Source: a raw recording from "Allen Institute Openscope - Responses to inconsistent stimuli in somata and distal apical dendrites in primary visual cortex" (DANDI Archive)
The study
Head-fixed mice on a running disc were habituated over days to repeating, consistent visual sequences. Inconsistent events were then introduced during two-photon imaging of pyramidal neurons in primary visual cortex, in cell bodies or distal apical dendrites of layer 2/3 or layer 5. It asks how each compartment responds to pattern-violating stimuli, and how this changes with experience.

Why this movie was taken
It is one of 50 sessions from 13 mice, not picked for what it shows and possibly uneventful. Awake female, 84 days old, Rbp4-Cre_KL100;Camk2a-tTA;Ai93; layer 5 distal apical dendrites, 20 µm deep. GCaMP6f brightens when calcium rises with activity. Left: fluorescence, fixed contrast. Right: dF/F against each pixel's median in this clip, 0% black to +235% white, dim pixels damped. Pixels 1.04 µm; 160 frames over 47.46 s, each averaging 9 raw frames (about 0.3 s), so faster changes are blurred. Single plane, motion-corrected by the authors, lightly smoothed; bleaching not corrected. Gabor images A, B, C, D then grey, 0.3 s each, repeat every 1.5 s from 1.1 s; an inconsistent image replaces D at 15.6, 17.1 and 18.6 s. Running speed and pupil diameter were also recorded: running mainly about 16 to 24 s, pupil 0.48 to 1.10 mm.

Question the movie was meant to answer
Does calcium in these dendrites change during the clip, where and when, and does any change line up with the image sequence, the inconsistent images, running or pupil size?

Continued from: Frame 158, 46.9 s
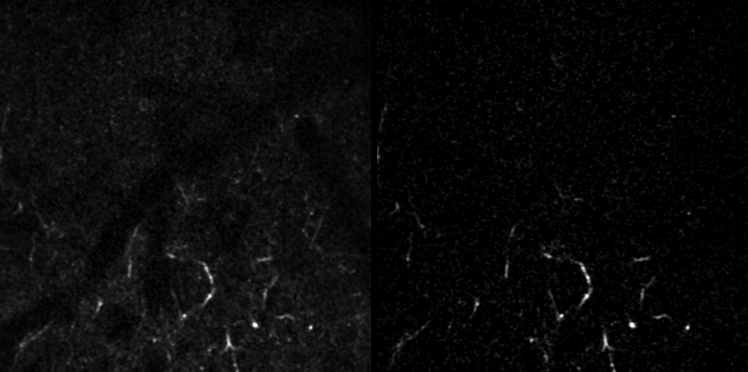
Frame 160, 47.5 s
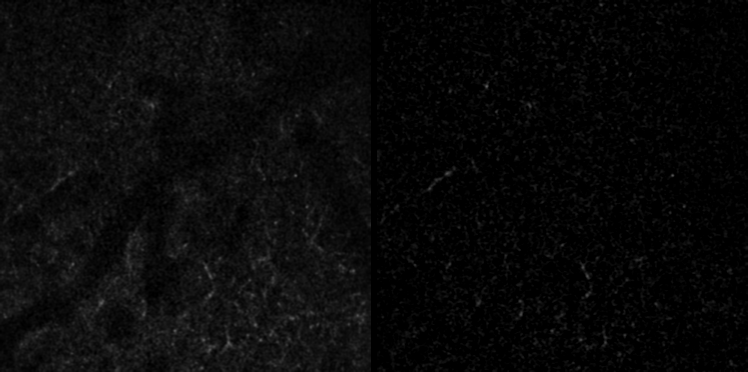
The lower tuft group holds for another 0.3 s, then clears steeply. At 47.2 s the curved dendrite, the forked one below it and several short branches stay bright, while two compact sites dim. A fine branching dendrite near the vessel fork extends, with thin pieces crossing the vessel shadow, part of the scattered set seen at 22.4 and 33.7 s. By 47.5 s the lower group is at about a fifth of its peak and the curved and forked dendrites keep faint outlines in place, as expected when spiking stops and GCaMP6f decays. One oblique far-side branch is newly raised. Resting texture is unchanged, so movement probably adds little.

The hold spans C and D, and the fall comes in grey. Across the clip no dendrite group answers every cycle, but after 15 s the tissue as a whole follows the images: diffuse fluorescence is lowest in A and highest in C to D, and new branches are least often recruited in A. A surprise response is not demonstrated. Activity is sparse while the pupil is small and frequent once it widens, with strong groups outlasting the main running bout.

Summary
Layer 5 pyramidal neurons extend apical tufts into layer 1, where feedback and modulatory inputs are known to meet signals from the cell's own spikes. GCaMP6f reports calcium entering these branches but cannot by itself separate local dendritic spikes from tuft-wide or back-propagated ones. In other layer 5 recordings from visual cortex, most tuft transients are shared across the tuft (PMC6974354).

The tufts began near rest (0.0 s), then showed brief rises at 0.9 to 2.1 s and 9.9 to 11.3 s. From 15.5 s, different groups were recruited in turn, with lulls between them and large rises at 16.7, 18.2, 19.7, 21.2, 22.7 and 24.2 s. Diffuse fluorescence rose from about 15.2 s and stayed up. Grouped signals continued after the main running bout, at 26.0 to 26.9, 28.1, 29.0 to 29.8, 32.2 to 33.1, 33.7, 36.1 to 37.3, 39.1, 42.4 to 45.4 and 46.9 to 47.2 s, strongest at 29.3 s.

Most events faded within about a second and a few held for longer; after each, the fall took about two 0.3 s samples, as spiking stops and calcium clears. Resting texture beyond the lit branches was largely preserved, so depth shift is unlikely to be the main cause, though small movements cannot be excluded.

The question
Calcium clearly changes, in scattered branches across the tissue and most often in its lower half.

*Images.* The tissue as a whole follows the sequence. After 15.4 s (21 cycles) diffuse fluorescence swings by about 2% either side of its mean, lowest in A and highest in C to D, and new branches are recruited least in A. Six successive cycles from 16.7 to 24.2 s each brought a large rise near B. Yet no group answers every cycle. Before 15 s any modulation was too weak to establish.

*Inconsistent images.* No surprise response is demonstrated. The 15.5 s rise was almost full in the sample containing the first one and had begun before it; activity declined after the second; the 18.5 s group began at 18.2 s, before the third. Three events cannot rule out a small effect.

*Running and pupil.* Dense activity began around the start of running and widening of the pupil. Two-second averages of active area follow pupil diameter (rank correlation 0.72) more closely than running speed (0.50), because strong events at 24 to 33 s came with the mouse almost still and the pupil at 0.85 to 1.10 mm. Slow running returned at 40 to 48 s, fastest at 42 to 44 s, with more events. Both measures drift slowly and the clip is short, so this is association, not cause. In a clip from another mouse of the study activity also rose during running, and in this mouse's earlier session with no running and a small pupil the rises were small. Cholinergic and noradrenergic axons, which track pupil and running in mouse cortex (PMC10238096), are a possible link.

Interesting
1. *Recurring dendrite sets.* The lower oblique branch, edge branch and compact sites lit at 11.3, 26.0, 36.1 and 42.7 s; the curved and forked dendrites at 21.2, 22.7, 29.0 and 46.9 s; and the set of 1.5 to 1.8 s again at 18.2 to 18.8 s. Sets combined differently from event to event, which fits separate neurons better than one moving plane. Each may be one tuft or several sharing input. Test with whole-session correlations and tracing to parent neurons.

2. *Held signals.* The set of 36.1 s stayed near peak for about 1.2 s and the small-vessel segments of 43.6 s for about 1.5 s, each then falling quickly. Sustained spiking or dendritic plateau potentials could do this. Confidence is moderate. Test with unaveraged frames and paired recording from cell bodies.

3. *Changing membership from cycle to cycle.* Recruitment is loosely paced by the images, but the dendrites differ. Mean orientation varies between repeats, so differently tuned tufts may answer each cycle, with arousal raising their gain. Confidence is low. Test by sorting cycles by orientation and pupil size over the whole session.

